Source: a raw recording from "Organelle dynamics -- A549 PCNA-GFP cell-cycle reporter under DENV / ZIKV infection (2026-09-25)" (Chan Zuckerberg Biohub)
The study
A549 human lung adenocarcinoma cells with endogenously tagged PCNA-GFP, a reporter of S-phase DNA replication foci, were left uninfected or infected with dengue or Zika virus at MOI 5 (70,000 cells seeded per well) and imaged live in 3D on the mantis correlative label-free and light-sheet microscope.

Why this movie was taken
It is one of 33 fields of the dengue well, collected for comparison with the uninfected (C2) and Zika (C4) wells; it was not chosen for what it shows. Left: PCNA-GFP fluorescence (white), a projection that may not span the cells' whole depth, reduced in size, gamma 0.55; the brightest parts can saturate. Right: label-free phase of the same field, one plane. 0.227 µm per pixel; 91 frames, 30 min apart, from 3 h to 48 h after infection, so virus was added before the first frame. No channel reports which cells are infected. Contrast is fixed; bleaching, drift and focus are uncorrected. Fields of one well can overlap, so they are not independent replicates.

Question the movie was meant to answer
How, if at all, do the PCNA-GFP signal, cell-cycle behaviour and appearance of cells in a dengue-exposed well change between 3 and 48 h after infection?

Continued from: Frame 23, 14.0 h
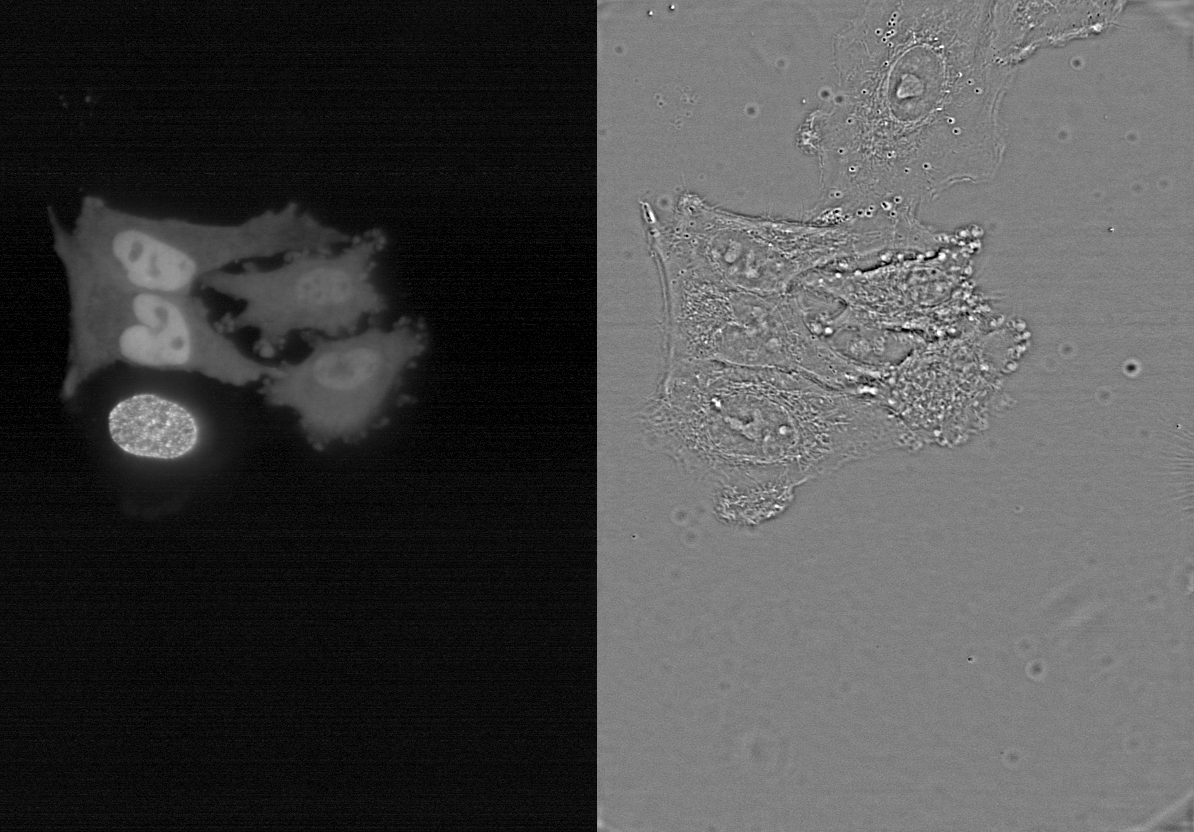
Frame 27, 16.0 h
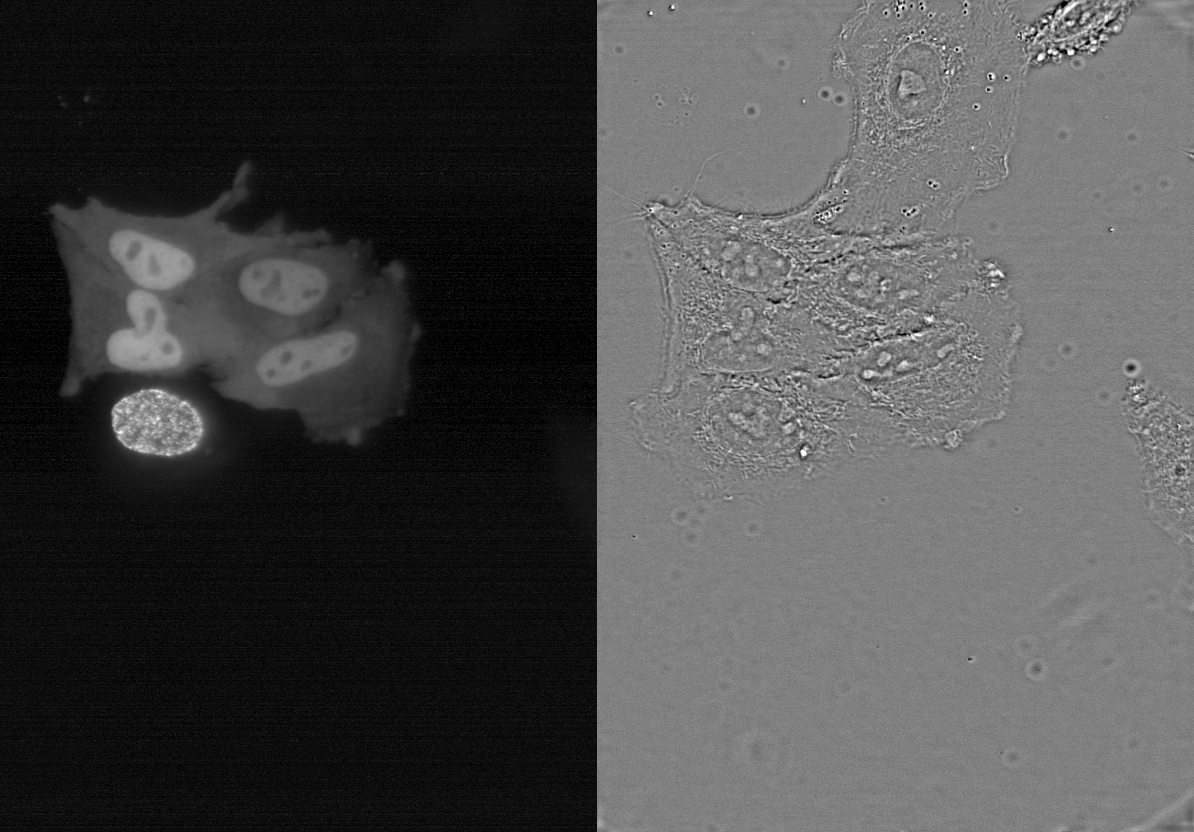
The right cell's daughters complete their return to G1. By 14.5 h most of their blebs have gone and the gaps beside them are closing; by 16.0 h both are flat and pressed against the older pair. Their nuclei enlarge and gain PCNA while the cytoplasm dims, as expected from continuing import, and nucleoli become distinct with no foci. Yet much PCNA remains cytoplasmic 2 h after division, although their mother had little. That weakens my lineage-trait idea for now: slow clearance after mitosis may contribute in both pairs, though the older pair remains brighter about 10 h after division.

The replicating nucleus, 11.5 h after S entry, keeps dense foci and shows a brighter rim by 16.0 h, supporting mid S. The older lower nucleus narrows between its lobes.

A cell at the upper edge rounds by 15.0 h and by 15.5 h is an elongated body covered in blebs, still unspread at 16.0 h. A possible lengthwise seam suggests two daughters pressed together after division, but without PCNA signal I cannot confirm it. Cycling continues without a recognisable dengue effect.

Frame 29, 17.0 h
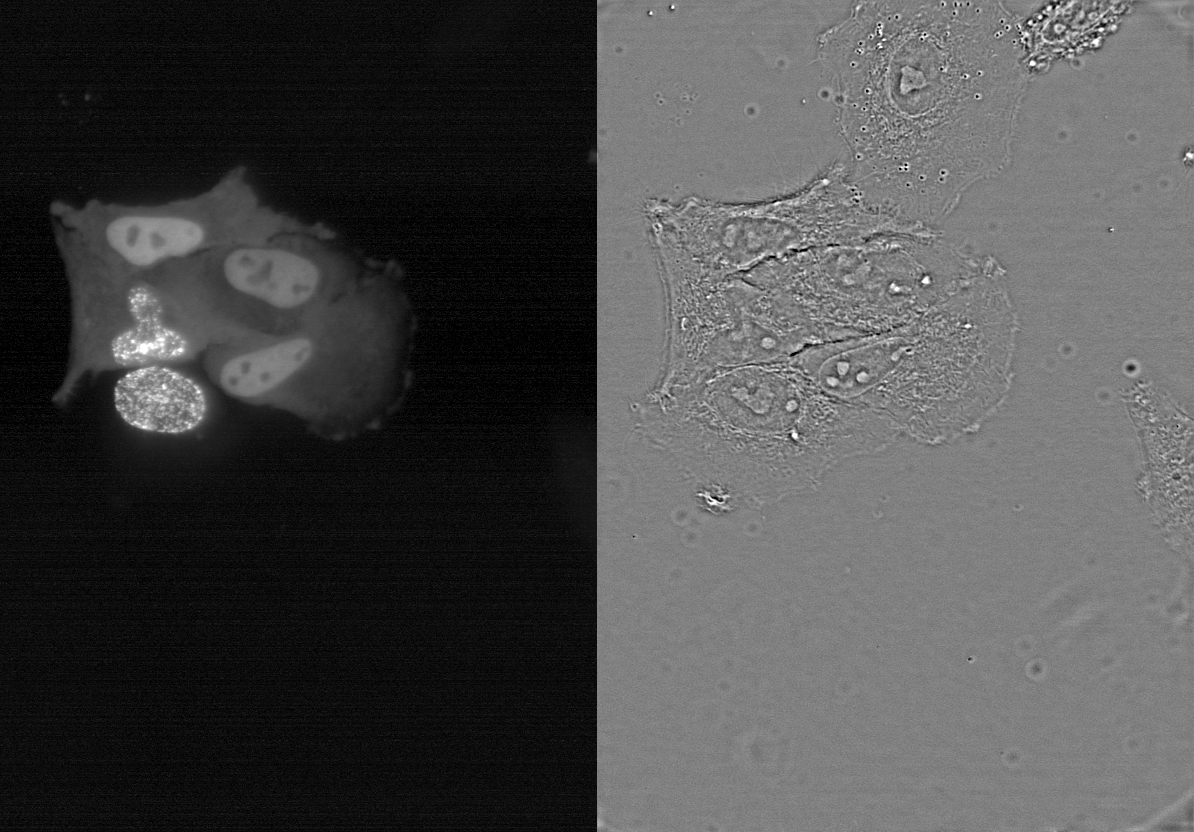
The older lower daughter leaves G1 and begins replicating its DNA. Its lobed nucleus is still smooth at 16.5 h, but by 17.0 h PCNA has condensed into bright foci and the diffuse pool between them has fallen, as clamps load onto DNA. Both lobes switch together, as expected if they share one nuclear interior and one S-phase trigger. G1 lasted roughly 9 to 11 h, so the lobed nucleus did not prevent S entry. The foci are coarse, with an intense patch near where the lobes join. Bright, coarse first foci also marked the elongated nucleus at 4.5 h and occur at S entry in uninfected cells of this experiment, so they need no folding, stress or repair to explain them.

Its sister remains smooth, so the two have separated in timing. The neighbouring nucleus, 12.5 h after S entry, keeps dense foci, with its rim less pronounced by 17.0 h. The younger pair stays in apparent G1. Dengue exposure has not stopped a cell born after virus addition from starting replication; its infection status remains unknown.

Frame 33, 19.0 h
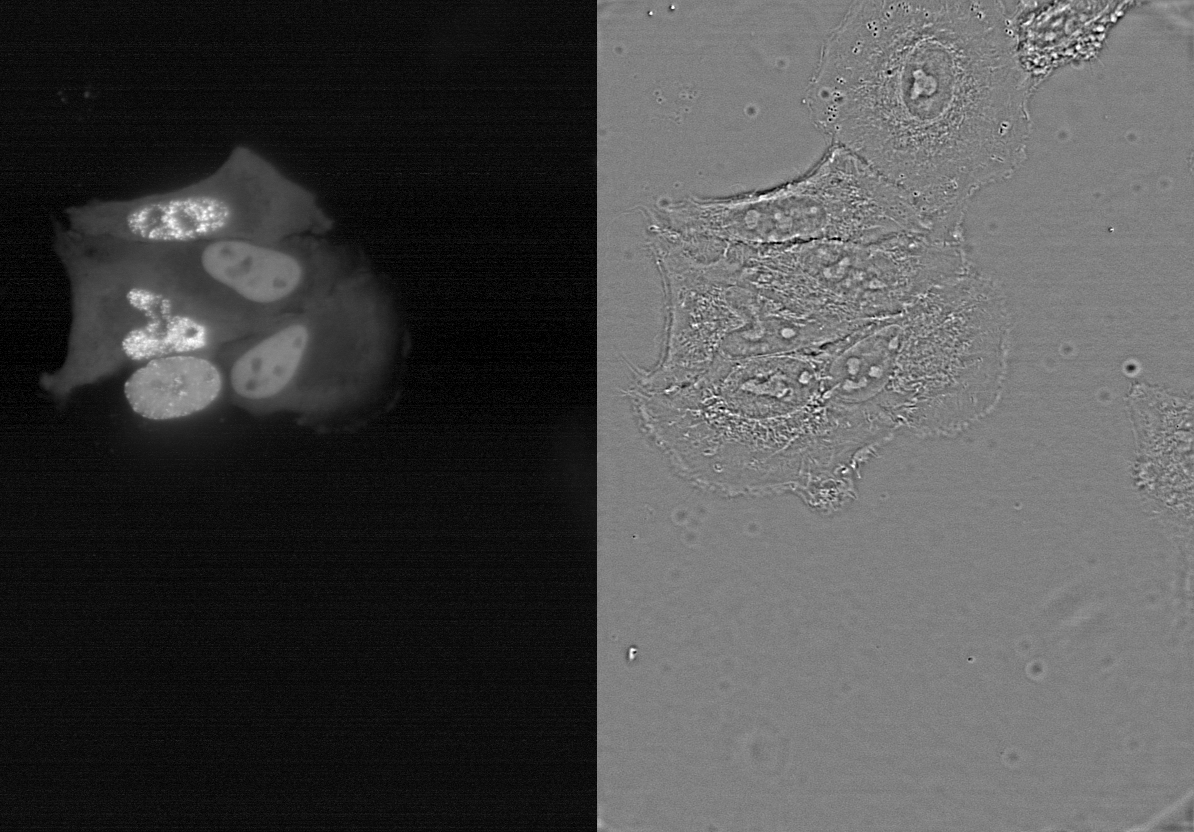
The upper older daughter now follows its sister into S phase. Its nucleus is smooth at 18.0 h but packed with PCNA foci around clear nucleoli by 18.5 h, so many clamps load within 30 minutes. The sisters entered S about 1.5 h apart, ordinary variation in G1 length. The upper nucleus is not lobed, and its first foci are coarse too, as is usual at S entry in these cells.

The neighbouring replicating nucleus changes the opposite way. Its dense foci persist at 17.5 h, but by 18.0 h only sparse spots and an internal cluster remain over a refilled diffuse pool, and this holds through 19.0 h. Nuclei beside it keep sharp foci, so clamps have really come off, about 13.5 h after S entry. Completion is one reading, but residual spots remain, the coarse late-S stage was never seen, and a similar loss at 12.0 h reversed, so a second pause in replication is at least as likely.

The younger pair stays focus-free, consistent with G1. S entry still proceeds 18 h after dengue exposure.

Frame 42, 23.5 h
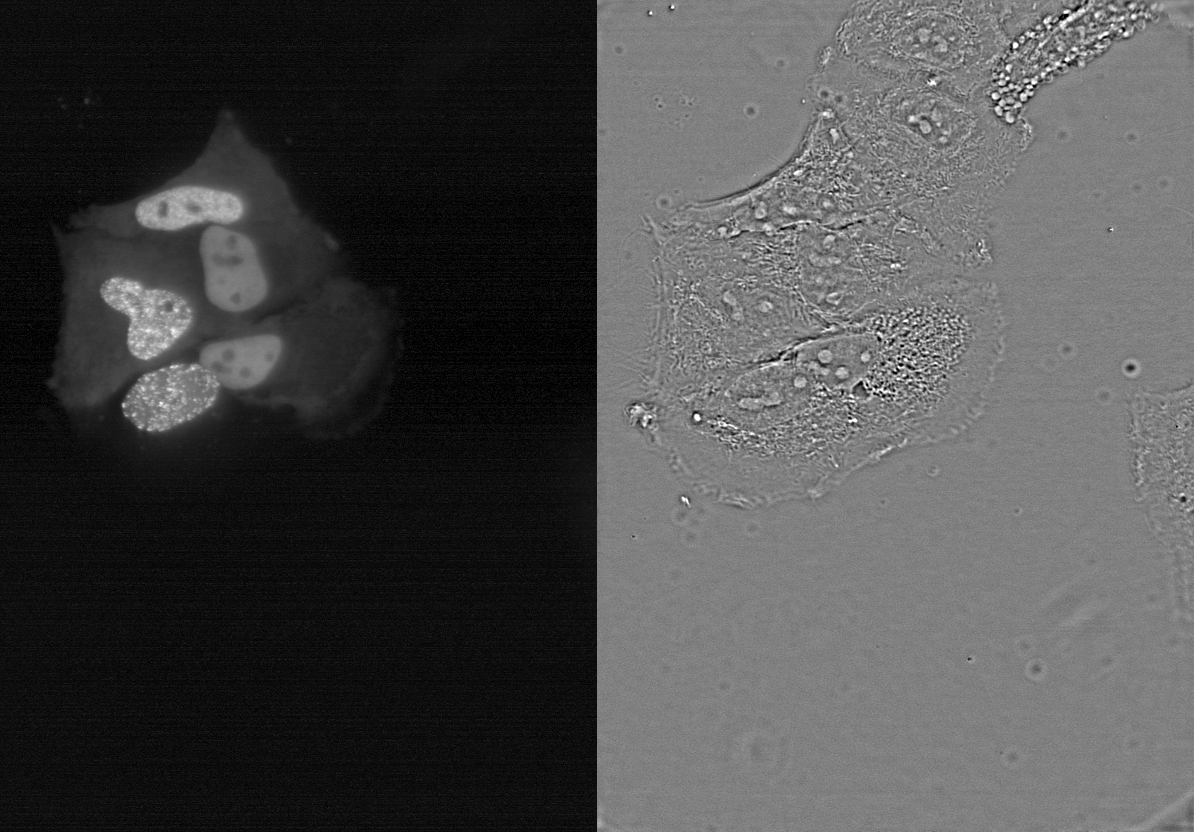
The long-replicating nucleus resumes loading PCNA, so it has not finished S phase. It stays mostly diffuse with faint residual foci through 22.0 h, then from 22.5 h reloads PCNA into many foci as the free pool drops, clearest at 23.0 to 23.5 h. Nineteen hours after S entry, and after a similar dip at 12.0 h, stalled and resumed replication is plausible; repair or re-replication without division cannot be excluded.

The older sisters keep replicating, but their foci become finer and the diffuse pool rises, most clearly in the upper nucleus, as in the normal passage from early to mid S. The lower nucleus fills out around its lobes. The younger pair remains in apparent G1, about 9.5 h after birth.

The upper-edge cell divides: it contracts onto retraction fibres at 22.0 h and is two nucleated cells by 22.5 h. One lies level with labelled cells yet lacks PCNA-GFP, so it probably lacks the tag. Its neighbour at the edge is still covered in blebs 8 h after rounding, far longer than the tagged daughters were.

At 23.5 h the lower younger cell's cytoplasm turns abruptly granular beside its nucleus, possibly vesicles or lipid droplets; this is not specific to dengue.

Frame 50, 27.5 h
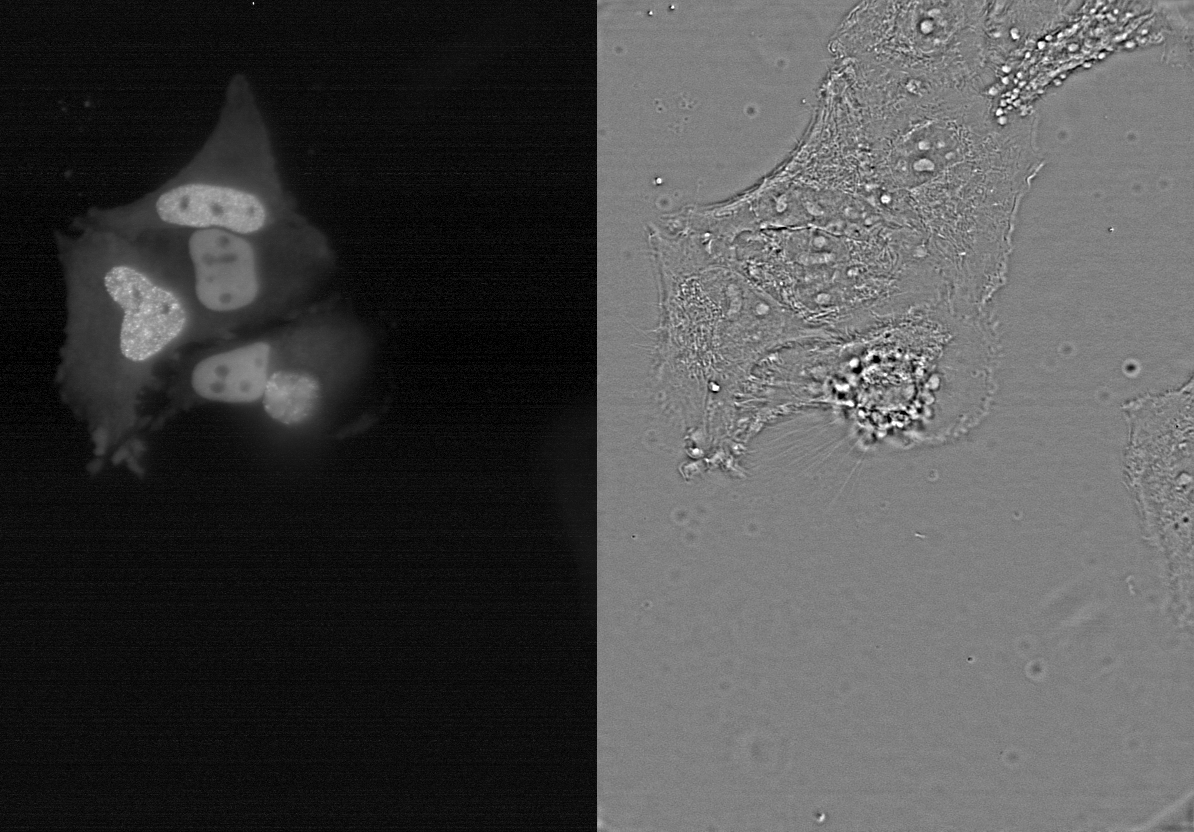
The long-replicating cell collapses, probably the start of death rather than normal mitosis. Its PCNA foci dwindle into a refilled diffuse pool by 25.0 to 25.5 h, the third and most complete unloading. From 24.0 h its cell body also thickens and draws in around the nucleus, opening dark gaps beside it while a thin margin stays spread. The nucleus then rounds, keeping only a few, mostly peripheral spots through 27.0 h. Within the next 30 minutes the cell tears back from its spread margin, leaving retraction fibres and becoming a compact mass full of globules or blebs. PCNA stays confined to a smaller, patchy nucleus rather than filling the cell, which argues against completed envelope breakdown, though prophase or a reversible contraction remains possible. Faltering replication about 23 h after S entry could have triggered this; dengue is another candidate, but infection is unmarked.

The older lower sister now extends knobbly protrusions into the vacated space. Both older sisters keep replicating, and the younger pair remains smooth, consistent with G1, 13.5 h after birth. The granularity in the lower younger cell fades to its earlier level by about 25.5 h.

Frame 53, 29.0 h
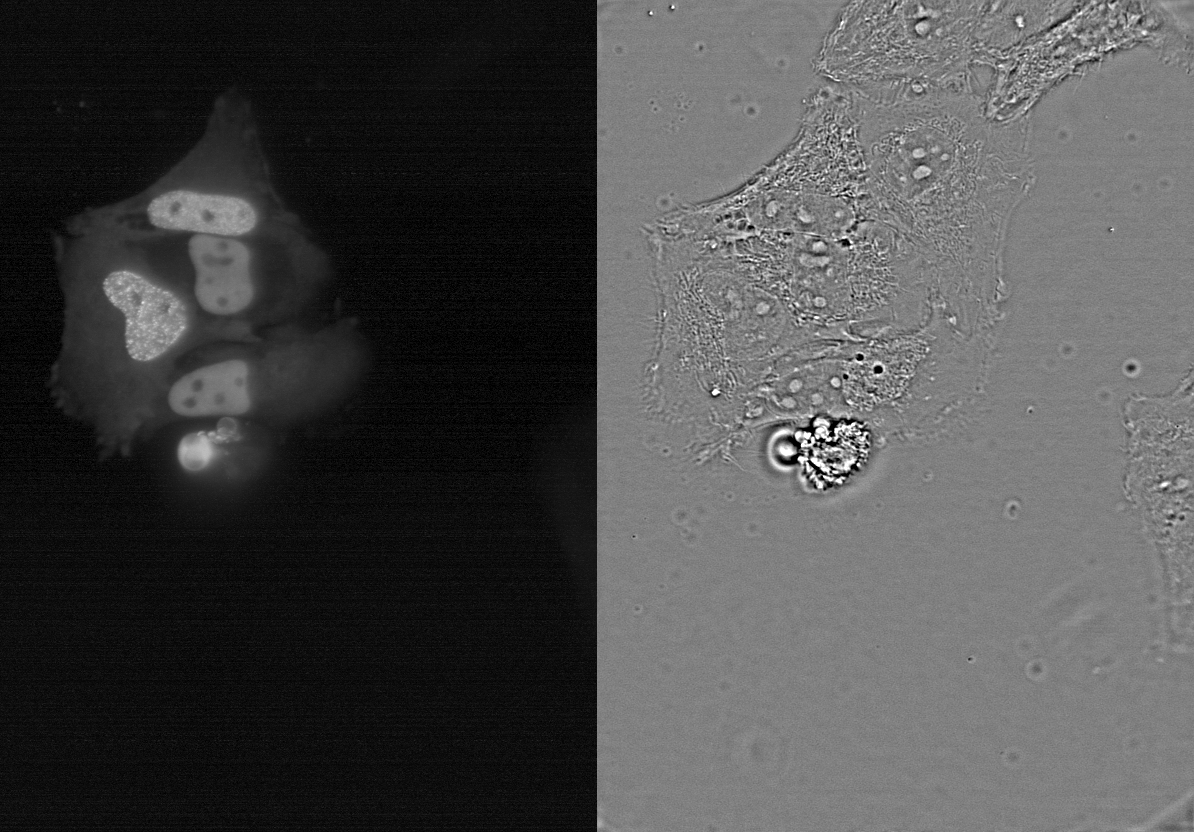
The collapsed cell is now dying, most likely by apoptosis, which settles the mitosis-or-reversible-contraction question left open at 27.5 h. By 28.0 h its patchy nucleus is gone: PCNA sits in a smooth round body beside a dense granular mass, with dimmer fragments or blebs between them, and the cell never respreads. The round body has a hollow centre at first, then fills more evenly by 28.5 h. It may be a condensed nuclear remnant or a large bleb holding PCNA released from a failing nucleus. It still retains the protein, so that compartment has not fully leaked. Collapse took about an hour, and the corpse changes slowly afterwards.

The lower older sister draws in its knobbly protrusions. Both older sisters keep their foci, while the younger pair, 15 h after birth, is still smooth. Dark, droplet-like bodies appear in the lower younger cell from 28.0 h, and PCNA-free vacuoles beside the upper sister's nucleus by 29.0 h; stress or lipid storage could explain these. At the upper edge, the cell that had blebbed since 15.5 h becomes smooth by 28.5 h, so prolonged blebbing need not end in death. Death follows faltering replication here, but dengue's role remains undetermined.

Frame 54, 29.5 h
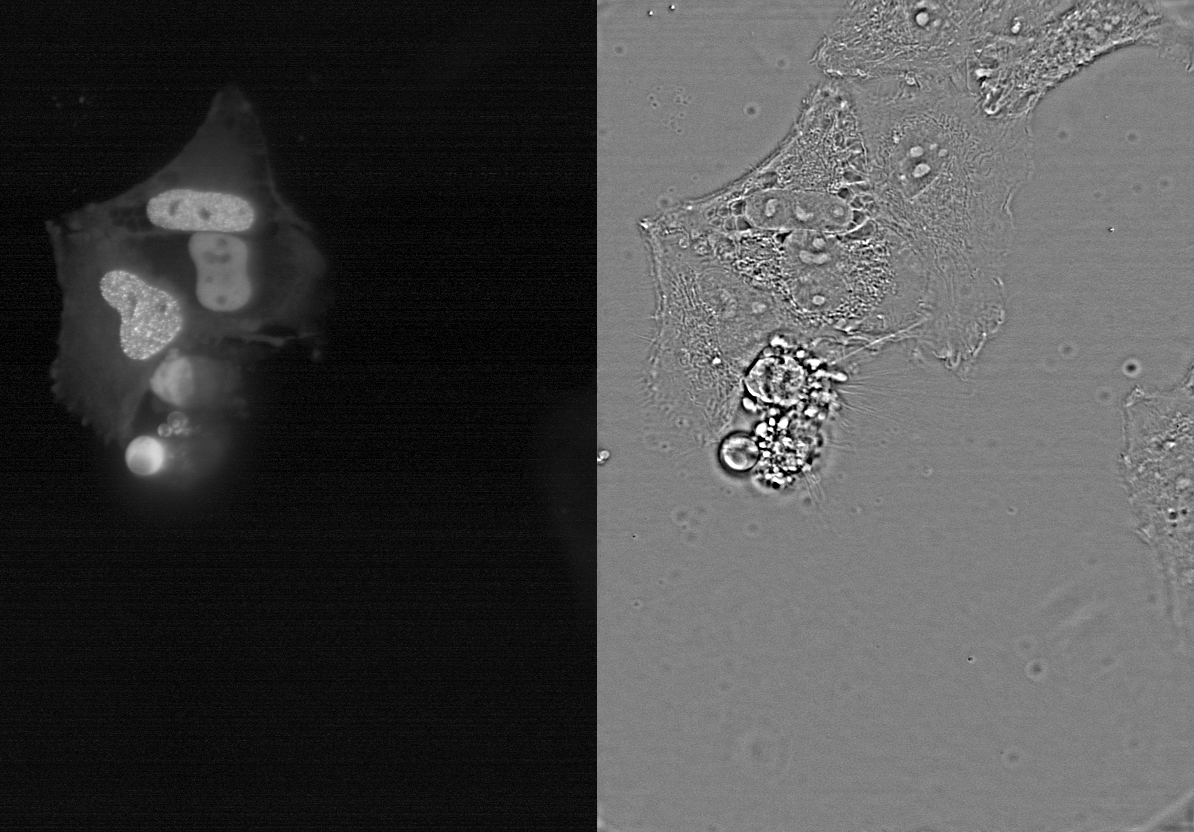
The lower younger cell now collapses, probably the start of a second death. In 30 minutes it withdraws from a broad spread into a rounded, heavily blebbing body, leaving long retraction fibres where its free edge had been. Normal mitosis is unlikely: this cell, born at 14.0 h, showed no replication foci in the sampled frames and so was apparently still in G1. Its PCNA also stays concentrated in a smaller, patchy nucleus with its clear nucleoli lost, resembling the first collapse at 27.5 h. The droplet-like bodies seen at 29.0 h may have been an early sign of stress.

The older corpse shifts with it, probably pulled by the contraction, and its round body still holds PCNA.

Two neighbouring deaths about 2 h apart could reflect infection, local damage or shared stress. Because this cell was not visibly replicating, faltering S phase cannot be a common trigger. Its sister stays spread with a focus-free nucleus, but the cytoplasm around that nucleus turns coarsely granular, and the upper older sister's vacuoles enlarge. Both older sisters keep their foci.

